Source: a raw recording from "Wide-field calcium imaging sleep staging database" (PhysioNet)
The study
A collection of GCaMP recordings from 12 mice at 16.81 Hz, with each 10 s epoch scored by the authors as wake, NREM sleep, REM sleep or artefact. The record given here does not state the GCaMP line, the scoring method or any treatment.

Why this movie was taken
It is one of many recordings in the sleep-staging collection, from mouse Ms2. This minute was picked to include a change of state if there was one, not for what it shows, so it may be uneventful. The authors' scores are: 0-10 s awake, 10-30 s NREM, 30-60 s REM. One panel shows live widefield calcium signal over the whole dorsal cortex, front apparently up; single cells are not resolved. Mid-grey is baseline, white +1.2%, black -1.2%; outside the brain is black. Contrast is fixed within this movie but differs between movies. The 504 frames cover 0-60 s, each the mean of 2, enlarged 4-fold. Scale not recorded. The whole-brain mean appears to have been removed, so shared slow waves are hidden and regions can look opposed. No stimulus is mentioned.

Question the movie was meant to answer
Does the spatial pattern or timing of cortical calcium signal differ between the scored states, and if so, how and where?

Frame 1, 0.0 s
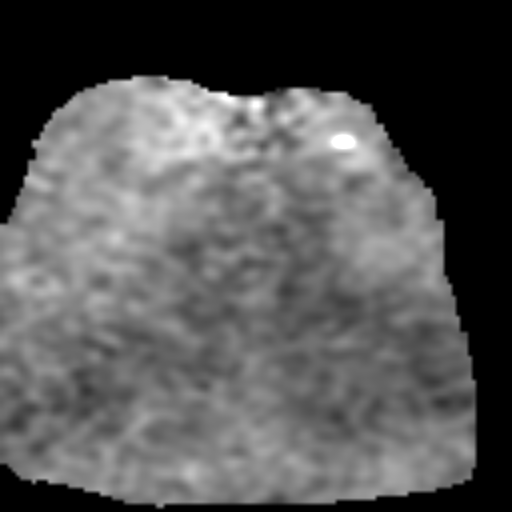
The dorsal cortex of mouse Ms2 fills the view: both hemispheres, running from frontal and motor areas through somatosensory cortex to retrosplenial and visual areas at the back. Neurons here carry GCaMP, which brightens when calcium enters during firing and synaptic input. Each point therefore pools many cells, probably mostly the dendrites and axons of the upper layers. In other work, thalamocortical loops and ascending cholinergic and noradrenergic input keep the awake cortex in varied, area-specific activity. Their withdrawal in NREM lets populations swing together between active and silent periods, and in REM cholinergic drive returns while noradrenergic neurons fall silent. The recording asks whether these regimes leave different spatial or temporal patterns.

The mouse is scored awake now. Frontal cortex sits above baseline, more clearly in one hemisphere, while a broad central-to-posterior territory lies modestly below it and the hindmost cortex is near baseline. That suggests relatively greater frontal activity, perhaps motor or arousal-related, but with the whole-brain mean removed, the posterior dip need not be real silence. The differences are weak and grainy, and one frame cannot identify a state. The tiny saturated frontal spot has no counterpart in the other hemisphere, and is more likely a local artefact or vessel than a cortical area activating.

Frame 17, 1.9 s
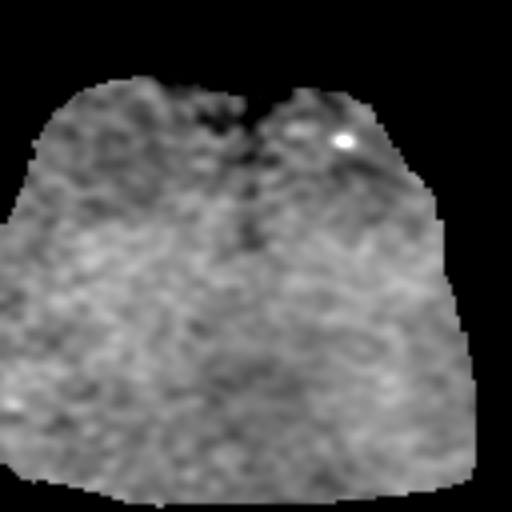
The awake cortex hands its relative activity from frontal to central areas in about half a second, after holding one pattern for more than a second. Frontal areas stay highest until about 1.3 s, while the posterior low narrows mainly to paired patches beside the midline, probably retrosplenial and medial parietal cortex. Central, probably somatosensory, cortex then lifts from about 1.3 s, and between 1.5 and 1.9 s frontal cortex drops below baseline as the posterior patches largely fade.

The near-mirror patches suggest coordination by callosal connections or shared thalamic input. In other work, slow frontal-to-posterior waves occur in quiet wakefulness as well as NREM, but central cortex rises slightly before frontal cortex falls and no front moves steadily backward, so a switch between networks, perhaps with a movement or a shift of attention, fits better than a travelling wave. Mean removal could also create part of the frontal fall as other areas rise.

The strong dark strip along the anterior midline follows the expected course of the sagittal sinus, so blood volume or slight movement may explain it better than neuronal silence. The frontal spot stays fixed through this interval, supporting the artefact reading.

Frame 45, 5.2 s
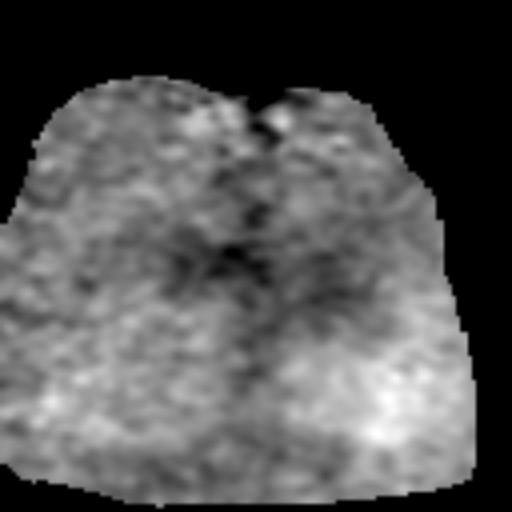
The awake cortex passes its strongest relative activity from somatosensory to posterior-lateral, probably visual, areas, and does so abruptly. From 2.1 s both hemispheres raise a large central-lateral patch, probably limb and whisker somatosensory cortex, while posterior cortex is low. These patches flash repeatedly and peak at about 3.5 s, at nearly +0.9% in one hemisphere. They then collapse within one or two frames, as posterior-lateral cortex of the opposite hemisphere climbs from about -0.4% to +0.6% by 3.8 s. That posterior rise dips near 4.7 s and returns at 5.0-5.2 s, while medial central cortex, probably medial motor and hindlimb areas, falls to about -0.7% on both sides.

Recurrent excitation and thalamocortical loops probably drive these regional bursts, with callosal fibres loosely pairing the hemispheres, and small movements or shifting attention could recruit them. A fall that quick probably outpaces GCaMP decay, so mean removal during the posterior rise, or movement, may sharpen the switch. Sinus blood may darken the midline core of the medial dip.

The frontal spot has faded; a transient vascular or optical artefact still seems likelier than neurons.

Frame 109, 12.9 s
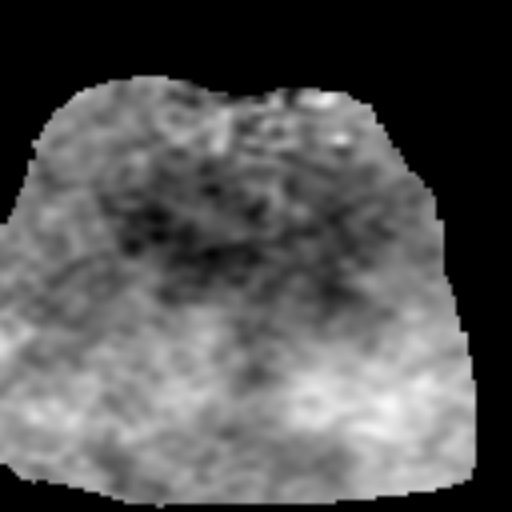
As scoring passes from wake to NREM at 10 s, the cortex takes on a front-to-back split, with medial frontal and motor areas low and posterior areas high. The medial dip from 5.2 s lasts until about 7.6 s and lifts almost to baseline by 8.3 s, after a brief frontal rise, while somatosensory cortex of one hemisphere swings from about -0.9% to above baseline. By 9.1 s, still scored awake, most of the anterior cortex is low and both posterior halves are raised. The split is deepest and widest at 10.7-11.0 s, reaching lateral motor cortex on both sides, then contracts toward a medial band by 12.9 s as posterior-lateral cortex of one hemisphere stays high.

Because the pattern precedes the boundary, it could reflect drowsiness inside a 10 s epoch or ordinary waking variation. From 10 s medial central cortex is below baseline in every frame, so this low is sustained, with its depth and edges varying. Motor populations are probably losing movement-related and arousal drive, but mean removal could deepen the dip as posterior cortex rises. Its lateral spread makes sinus blood alone an insufficient explanation, though wider blood-volume change remains possible.

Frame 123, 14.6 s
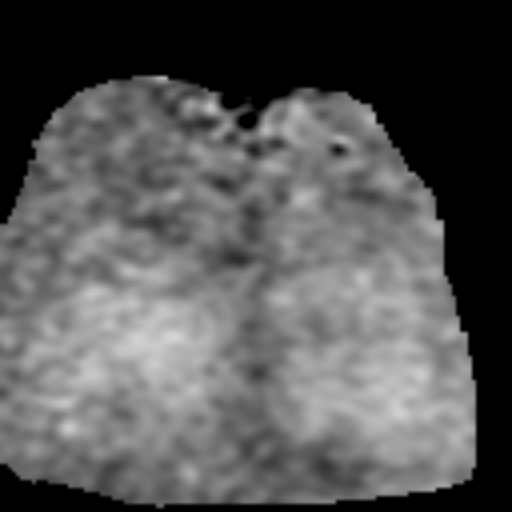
The front-to-back split of early NREM becomes shallower within about two seconds, but its medial core stays low. Lateral motor cortex climbs part of the way toward baseline by 13.7 s as the strong one-sided posterior rise eases. By 14.6 s the low has shrunk mainly to medial central cortex and one paramedian side, where it still averages about -0.5%, with single frames such as 14.6 s showing it much fainter. Both hemispheres keep broad, modestly raised central-to-posterior patches, probably parietal and neighbouring somatosensory and visual cortex, while the hindmost cortex is lower.

Lateral motor populations are probably regaining recurrent or thalamocortical drive while the medial ones remain held down, with callosal fibres helping pair the sides. This partial recovery could belong to the slow fluctuations known in NREM, but wakefulness here also shifted on this timescale. Since mean removal ties the front and back together, either could drive the fading contrast.

The low extends beyond the midline on one side, so sinus blood cannot account for all of it.

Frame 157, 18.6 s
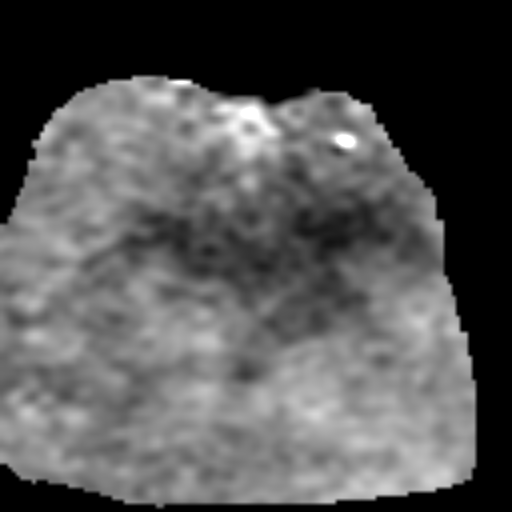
The low in motor cortex moves between territories during scored NREM while its medial central core never lets go. The low is shallow at 15.3 s. At 16.4-16.9 s medial motor cortex deepens to about -0.8% across the midline, reaching forward toward frontal cortex. By 17.8 s that forward part has recovered to about -0.2%, but lateral motor cortex of one hemisphere is now dropping to about -0.6%, and by 18.6 s a band spans both sides, still deeper on the leading side and reaching back toward parietal cortex. Medial central cortex stays near -0.6% throughout.

Local recurrent excitation probably weakens in one part of the motor network as it recovers in another, with callosal and local connections spreading the low. Regional slow-wave silences of this kind are known in NREM, though mean removal or blood volume could shape these lows.

The frontal-pole midline and frontal spot brighten together from 17.9 s. The spot's paired bright and dark edges suggest slight movement of a sharp feature, though the midline could also reflect vascular change.

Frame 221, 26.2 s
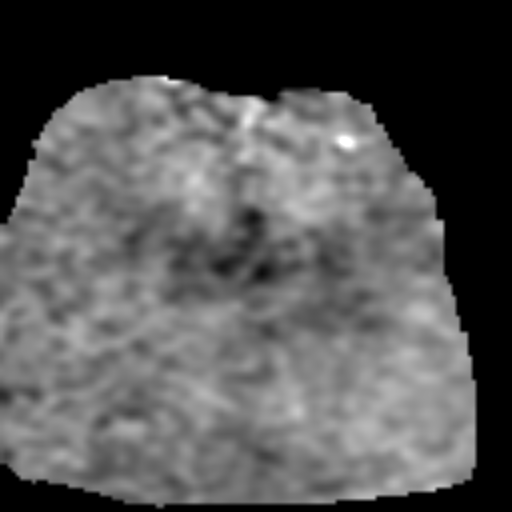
The motor cortex stays low through scored NREM, with one much broader collapse. From 18.6 to 22 s the band continues across medial central cortex at -0.6 to -0.9%, while the frontal part of medial motor cortex nearly recovers at 19-20 s and then sinks again. At 23.6-23.8 s motor and adjoining medial somatosensory cortex plunge on both sides while posterior-lateral, probably visual and parietal, cortex rises, more strongly in one hemisphere. The collapse flickers, weakening for single frames such as 24.9 s, but outlasts them to about 25.4 s. By 26.2 s a medial central low remains behind paired, slightly raised frontal patches.

Motor populations probably lose recurrent drive together and then recover, the lateral and frontal parts first. At its peak the deep low covers about twice the area of the largest awake one. That fits regional down-regulation in NREM, but a low of nearly two seconds is long for a single slow-wave silent period, so a run of them, withdrawn thalamic drive or blood volume are alternatives. Mean removal could deepen it as posterior cortex rises, and its sharp midline streak and round core suggest vessels also contribute.

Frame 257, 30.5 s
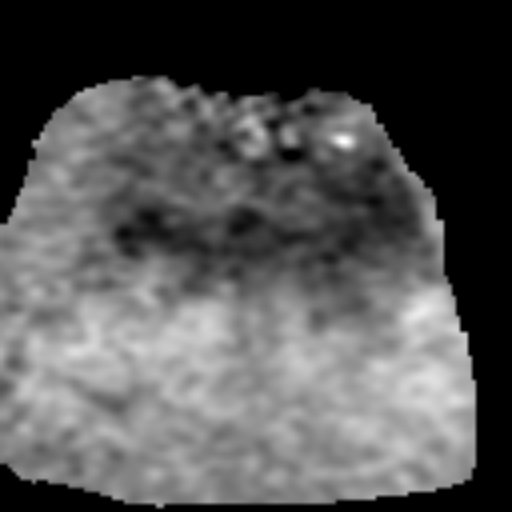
The cortex reaches the scored NREM-REM boundary with its motor low already in place; the largest event is a frontal surge beforehand. From about 26.4 s both frontal poles rise, peaking near +0.8 to +0.9% at 26.9 s and again near 27.6 s, while central motor and medial somatosensory cortex stays low, the low trailing backward farther in one hemisphere. Lateral motor cortex lifts almost to baseline for about a second as parietal cortex dips. The surge fades by 28.4 s, and the motor band then flickers in depth. At 30.5 s it deepens briefly, taking in frontal cortex as parietal and visual areas rise.

Medial central cortex stays below baseline in every frame, so the band is continuous, and no abrupt change of pattern marks 30 s. The frontal surge could be a brief arousal or movement, or a frontal burst of NREM activity. In other work REM brings suppressed motor cortex and more active retrosplenial and visual cortex [PMC9653484], but the same split was present at 9-13 s and 23.7 s, and mean removal links its halves.

The thin, branching dark lines at 29.1 s look like surface vessels, so blood volume, known to climb through REM over tens of seconds [PMC7758068], may contribute to these lows.

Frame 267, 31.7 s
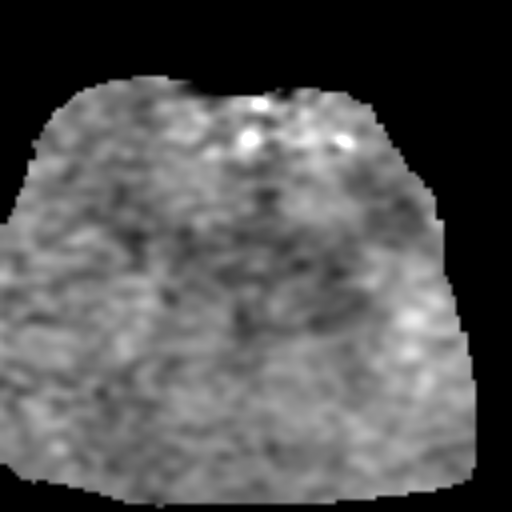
The motor cortex stays low as scored REM begins, and a fast flicker rides on the low. By 30.8 s frontal cortex has rebounded and the broad posterior rise has mostly faded, leaving a narrower motor and medial somatosensory band. It deepens at 30.5, again at 30.9 and at 31.4 s, and is faint for single frames between, but lateral motor cortex averaged over a second never rises above about -0.4% on either side. Lateral cortex of one hemisphere, probably sensory, stays raised throughout.

The flicker repeats roughly every 0.4-0.5 s and moves motor and parietal cortex in opposite directions. It has been just as large since the awake start, so it is not a sign of REM. Motor populations could be briefly pausing, and in other work cortical calcium fluctuates at delta and slower rates most strongly in REM, without tracking EEG slow waves [PMC9653484]. Breathing, undersampled heartbeat pulsation or slight movement, split into opposed halves by mean removal, could look the same. The steadier signal is the underlying low, which continues from NREM without a step at the boundary.

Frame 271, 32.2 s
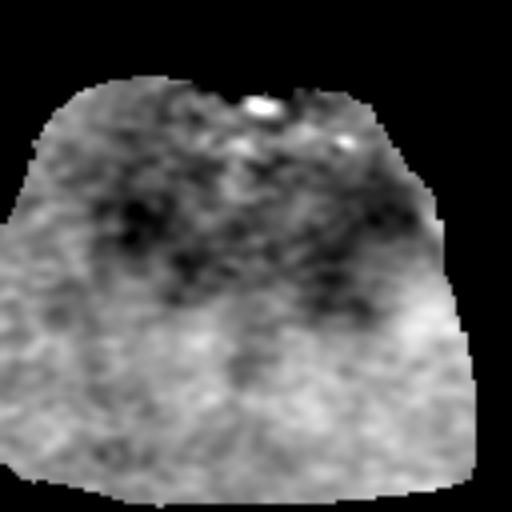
The motor cortex deepens its standing low about 2 s into scored REM, this time most visibly from paired lateral sites. By 31.8 s a focus has darkened on each side, probably in lateral motor or adjoining forelimb and mouth sensory cortex. Both deepen through 32.1 s, and by 32.2 s the low spans the anterior cortex, with prongs reaching back toward medial somatosensory cortex. Frontal cortex then partly joins the fall while posterior cortex rises. Lateral sensory cortex of one hemisphere stays high.

The near-simultaneous darkening suggests shared thalamic or callosal coordination. Populations in these foci probably reduce firing and neighbours follow, and calcium clearance and GCaMP decay would stretch the decline over about half a second. Lateral motor cortex goes from about -0.4% to -0.7%, so this is a deepening of activity already below baseline, only modestly larger than the fast flicker around it. The midline is shallower than the flanks, so sinus blood cannot explain the pattern, though mean removal may link the frontal fall to the posterior rise. A similar front-low split also occurred in wake and NREM.

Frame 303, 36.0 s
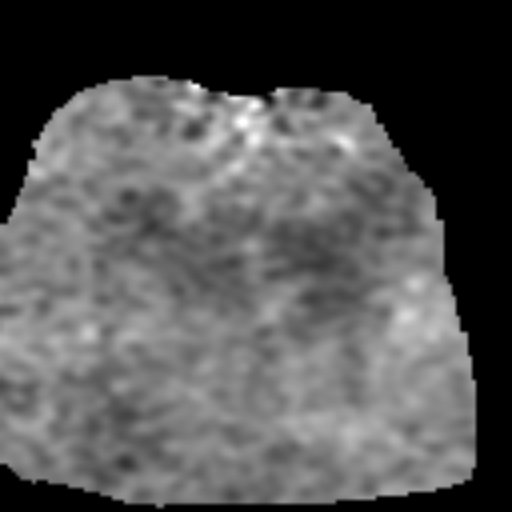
The motor and medial somatosensory cortex holds a bilateral low through this stretch of scored REM. It is broadest around 33.3-33.7 s, crossing the midline at about -0.6 to -0.8%. By 35.4 s the frontal edge and medial motor cortex have recovered partly, leaving the paired lateral foci and their prongs. At 36.0 s the low looks faint, but only for one frame; lateral motor cortex of one hemisphere still averages about -0.6%.

The frontal edge lifts first, so activity probably re-enters from there or drive returns there sooner. In other work, pyramidal cells of mouse sensorimotor cortex lower their calcium activity in REM without any rise in parvalbumin-cell activity [PMC8143210], and widefield imaging finds motor cortex suppressed in REM [PMC9653484]. Reduced excitatory drive is therefore at least as likely as stronger local inhibition here. Local slow waves could add the brief deepenings but would not by themselves hold a low for seconds. Posterior cortex is only modestly raised, and mean removal could contribute to that.

Lateral sensory cortex in one hemisphere stays raised throughout; sustained local input or a vascular change could explain that.

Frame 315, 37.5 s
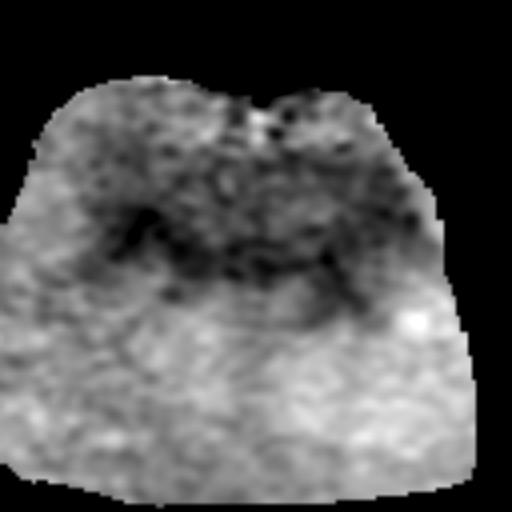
The motor and medial somatosensory cortex remains low through scored REM, and at its end the low widens forward as posterior cortex surges. The paired lateral foci and the band joining them are present in nearly every frame from 36.1 to 37.2 s, deeper at 36.4 s and shallower near 36.8 s, with the frontal pole high at first. From about 37.4 s the low deepens and spreads into frontal motor cortex, while posterior cortex rises in both hemispheres, reaching about +0.7 to +0.8% posterior-laterally in one.

Reuse of the same foci suggests a fixed sensorimotor circuit held down by weak thalamic or recurrent drive, its depth varying under shared timing. The small changes at 36-37 s are no larger than the flicker present since wakefulness, so they do not establish a 1 s rhythm. The wider event at 37.4 s stands out because it recruits frontal and posterior-lateral cortex as well. Posterior bursts in REM are known to follow pontine waves and accompany eye movements [PMC9653484], which could explain it, though neither was recorded here. Mean removal probably exaggerates the front-back contrast.

Lateral sensory cortex of one hemisphere brightens with the wider event but was already high.

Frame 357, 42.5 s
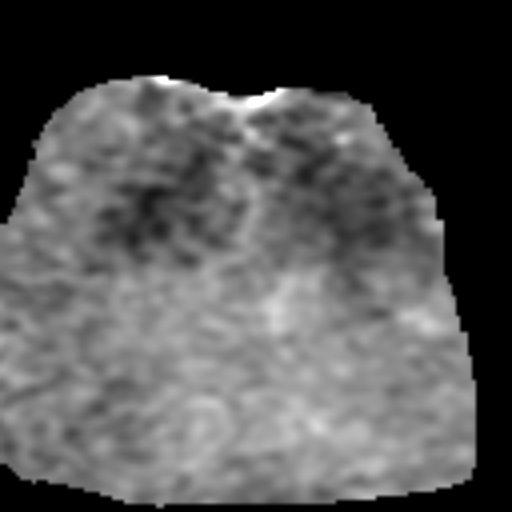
The motor low changes its layout during this stretch of scored REM: the medial cortex recovers while the lateral territories stay down. Lateral motor cortex holds at about -0.6 to -0.9% on both sides and returns to baseline in no frame. Medial central cortex, at about -0.6% at 37.2 s, climbs to -0.4% at 40 s and near -0.1% at 42.5 s, splitting the band into a pair. The low also spreads forward over frontal motor cortex of one hemisphere, and parietal and retrosplenial cortex rise slowly to about +0.3 to +0.4%.

The gradual exchange looks like a change in sustained input, with lateral motor and forelimb populations losing drive while medial and posterior networks gain it. That agrees with other widefield work in which motor cortex is suppressed and retrosplenial cortex is most active in REM [PMC9653484]. Fast flicker continues on top, and makes the low look lighter in single frames such as 42.5 s. A change over several seconds is also slow enough for blood volume, which rises through REM [PMC7758068], and mean removal ties the posterior gain to the anterior loss.

The bright frontal midline, trailing backward from 39.1 s, probably reflects sinus or movement changes.

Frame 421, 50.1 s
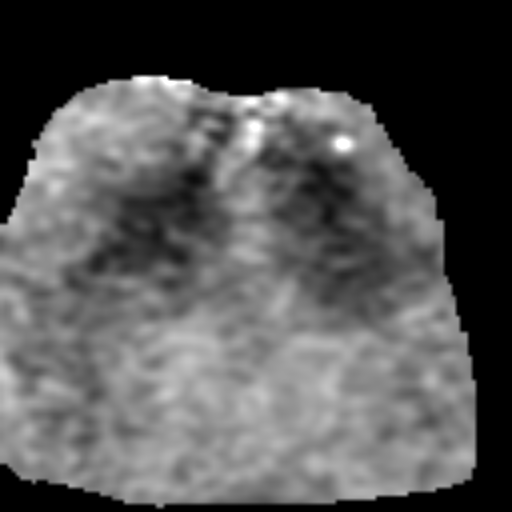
The cortex holds a lasting split through mid-REM: paired lateral motor and forelimb sensory territories stay low in every frame, while medial central cortex between them stays near or slightly above baseline. Depth and extent still fluctuate. One hemisphere deepens and reaches farther back at 43.8 s, both ease to about -0.4% near 45 s during a brief frontal rise, and the same hemisphere is lower again, over frontal motor cortex too, through 48.8 s. By 50.1 s both sides are similar. Parietal and retrosplenial cortex rises at 43.8 s and most strongly at 46.6-48.4 s, the second time spreading forward along the midline.

Weak thalamic drive or sustained inhibition probably holds the lateral populations down, while retrosplenial and visual drive, known to dominate REM [PMC9653484], may favour posterior and medial cortex. The changing asymmetry suggests each hemisphere is partly regulated locally. Mean removal matters, since the posterior rises are broad, and slow blood-volume change could contribute; the frontal spot's steady brightening fits vascular or optical drift.

A lasting motor low also ran through NREM, in medial cortex. What is new in mid-REM is where it sits, in lateral territories with the medial strip released.

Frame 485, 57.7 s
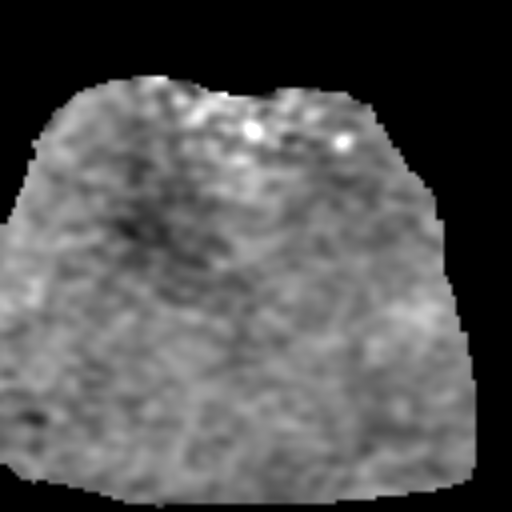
The paired motor and forelimb sensory territories stop acting as a matched pair late in REM: one hemisphere's low persists while the other's lifts, returns and lifts again. Both are low at 51.3 s as medial cortex between them brightens. At about 51.6-52.0 s one side jumps to about -0.2% within half a second, while the other holds at -0.5 to -0.8%. The lifted side sinks again to about -0.5% by 54-55 s, joining its partner, and by 57.2 s has risen once more to about -0.2%. The persistent side shallows to about -0.4 to -0.5% at 57.2-57.7 s without reaching baseline.

Shared thalamic or callosal timing probably drives the joint lows, while local inhibition or recurrent excitation lets each hemisphere recover separately. Parietal cortex subsides toward +0.2% as the lows shallow, so mean removal may link these changes, but it cannot alone explain the asymmetry. Small dark cores may be vessels.

The low that lasted through mid-REM therefore continues in one hemisphere and has become intermittent in the other, so the drive holding lateral motor cortex down can be released on one side alone.

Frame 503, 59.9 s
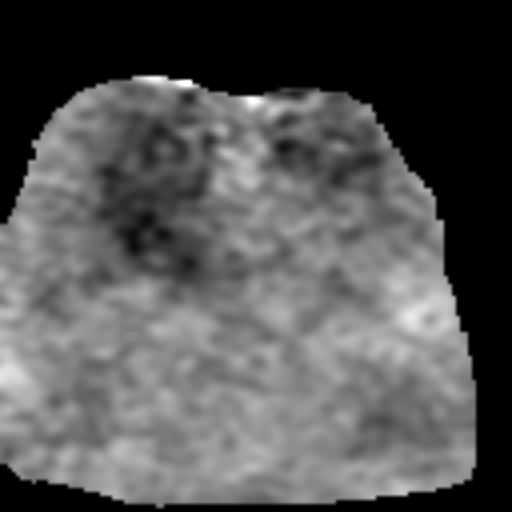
The lateral motor and forelimb sensory cortex ends scored REM lopsided, as it has been since about 52 s. The persistent hemisphere stays low: it deepens to about -0.7% at 58.4 s, eases to about -0.4% near 59.0 s and sinks again by 59.9 s from frontal to forelimb cortex. The other hemisphere joins modestly at 58.4 s, mainly in frontal motor cortex, then lifts almost to baseline laterally by 59.9 s while staying low frontally. The medial frontal strip between them stays raised, and posterior-lateral cortex has fallen slightly below baseline in one hemisphere.

Shared thalamic or callosal input probably times the joint dip, with local inhibition or weaker recurrent excitation setting each side's depth. The brief deepenings, like the single-frame fading at 58.1 s, are no larger than fluctuations already present in wake, so their spacing is not evidence for a REM rhythm. Posterior cortex is only mildly raised at 59.9 s, so mean removal cannot easily explain the lopsided low; unequal blood volume could.

The late-REM state here is thus a lasting one-sided low beside a preserved medial strip, with the opposite side moving in and out of it.

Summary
Dorsal cortical populations carrying GCaMP report pooled calcium, probably set by recurrent excitation, local inhibition, thalamocortical and callosal input, and arousal-related modulators. While scored awake, the cortex switched its strongest relative activity between frontal (0-1.4 s), somatosensory (2.1-3.5 s) and posterior-lateral areas (from 3.7 s), each change taking half a second or less. A front-low, posterior-high split appeared by 9.1 s, before the NREM boundary, and its medial central core then stayed below baseline in every NREM frame. It widened at 10.7-11.0 s and most at 23.6-25.4 s, and a frontal surge passed at 26.4-28 s. The same low ran across the scored REM boundary without a step. In REM its lateral motor and forelimb territories stayed low, while medial cortex recovered gradually (about 37-43 s) and parietal and retrosplenial cortex rose, most at 46.6-48.4 s. From about 52 s one hemisphere lifted intermittently and the other stayed low to the end. A flicker at roughly 2-3 Hz, opposed between motor and parietal cortex, rode on all three states at similar size. Reduced drive or local inhibition probably contribute, but relative signal cannot prove either.

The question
Partly: patterns differed across this minute, in timing and place. About 37% of the spatial contrast in scored wake was a fixed 10 s pattern, against about 70% in NREM and 73-84% in REM; at any one moment awake contrasts were only slightly weaker. NREM and early REM shared a low centred on medial motor cortex. Mid-REM moved it to paired lateral motor and forelimb cortex, with medial cortex released and parietal and retrosplenial cortex raised. That agrees with work finding motor cortex suppressed and retrosplenial cortex most active in REM [PMC9653484]. Fast fluctuations did not separate the states. In two other mice of this collection crossing from NREM to REM, posterior cortex also gained on anterior cortex by the last 10 s of REM, but other recordings show posterior-high splits in wake and anterior-high ones in NREM, and lasting patterns in wake. So the split and its persistence are not state markers; a relative posterior gain within a recording is the better candidate. One bout per state, slow drift, mean removal and blood volume limit the claim.

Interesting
1. The motor low moved from a medial band to paired lateral territories within REM (about 37-43 s), several seconds after the scored boundary. Confidence in the relocation is good; a change in thalamic or medial-network drive is a guess, and REM blood volume, which climbs over tens of seconds [PMC7758068], is a rival. Repeat over many REM bouts with haemodynamic correction and without mean removal, and record spikes in both territories. In sensorimotor cortex, pyramidal calcium falls in REM without a rise in parvalbumin-cell activity [PMC8143210], so test excitatory input as well as inhibition.

2. Late-REM hemispheres separated (from about 52 s) around a preserved medial strip, one side staying low throughout. Callosal or thalamic input could time shared lows while local circuits set their depth. The asymmetry is clear; its cause is speculative. Test more REM bouts with EMG and whisker video, then silence callosal input.

3. Lateral sensory cortex in one hemisphere was raised for most of the minute from about 4 s, across all three states, dipping near 51 and 56.5 s. Such persistence makes whisker twitches alone unlikely; steady local drive or a vessel is possible. Confidence in a neuronal cause is low. Compare calcium-independent reflectance, whisker video and local spiking.

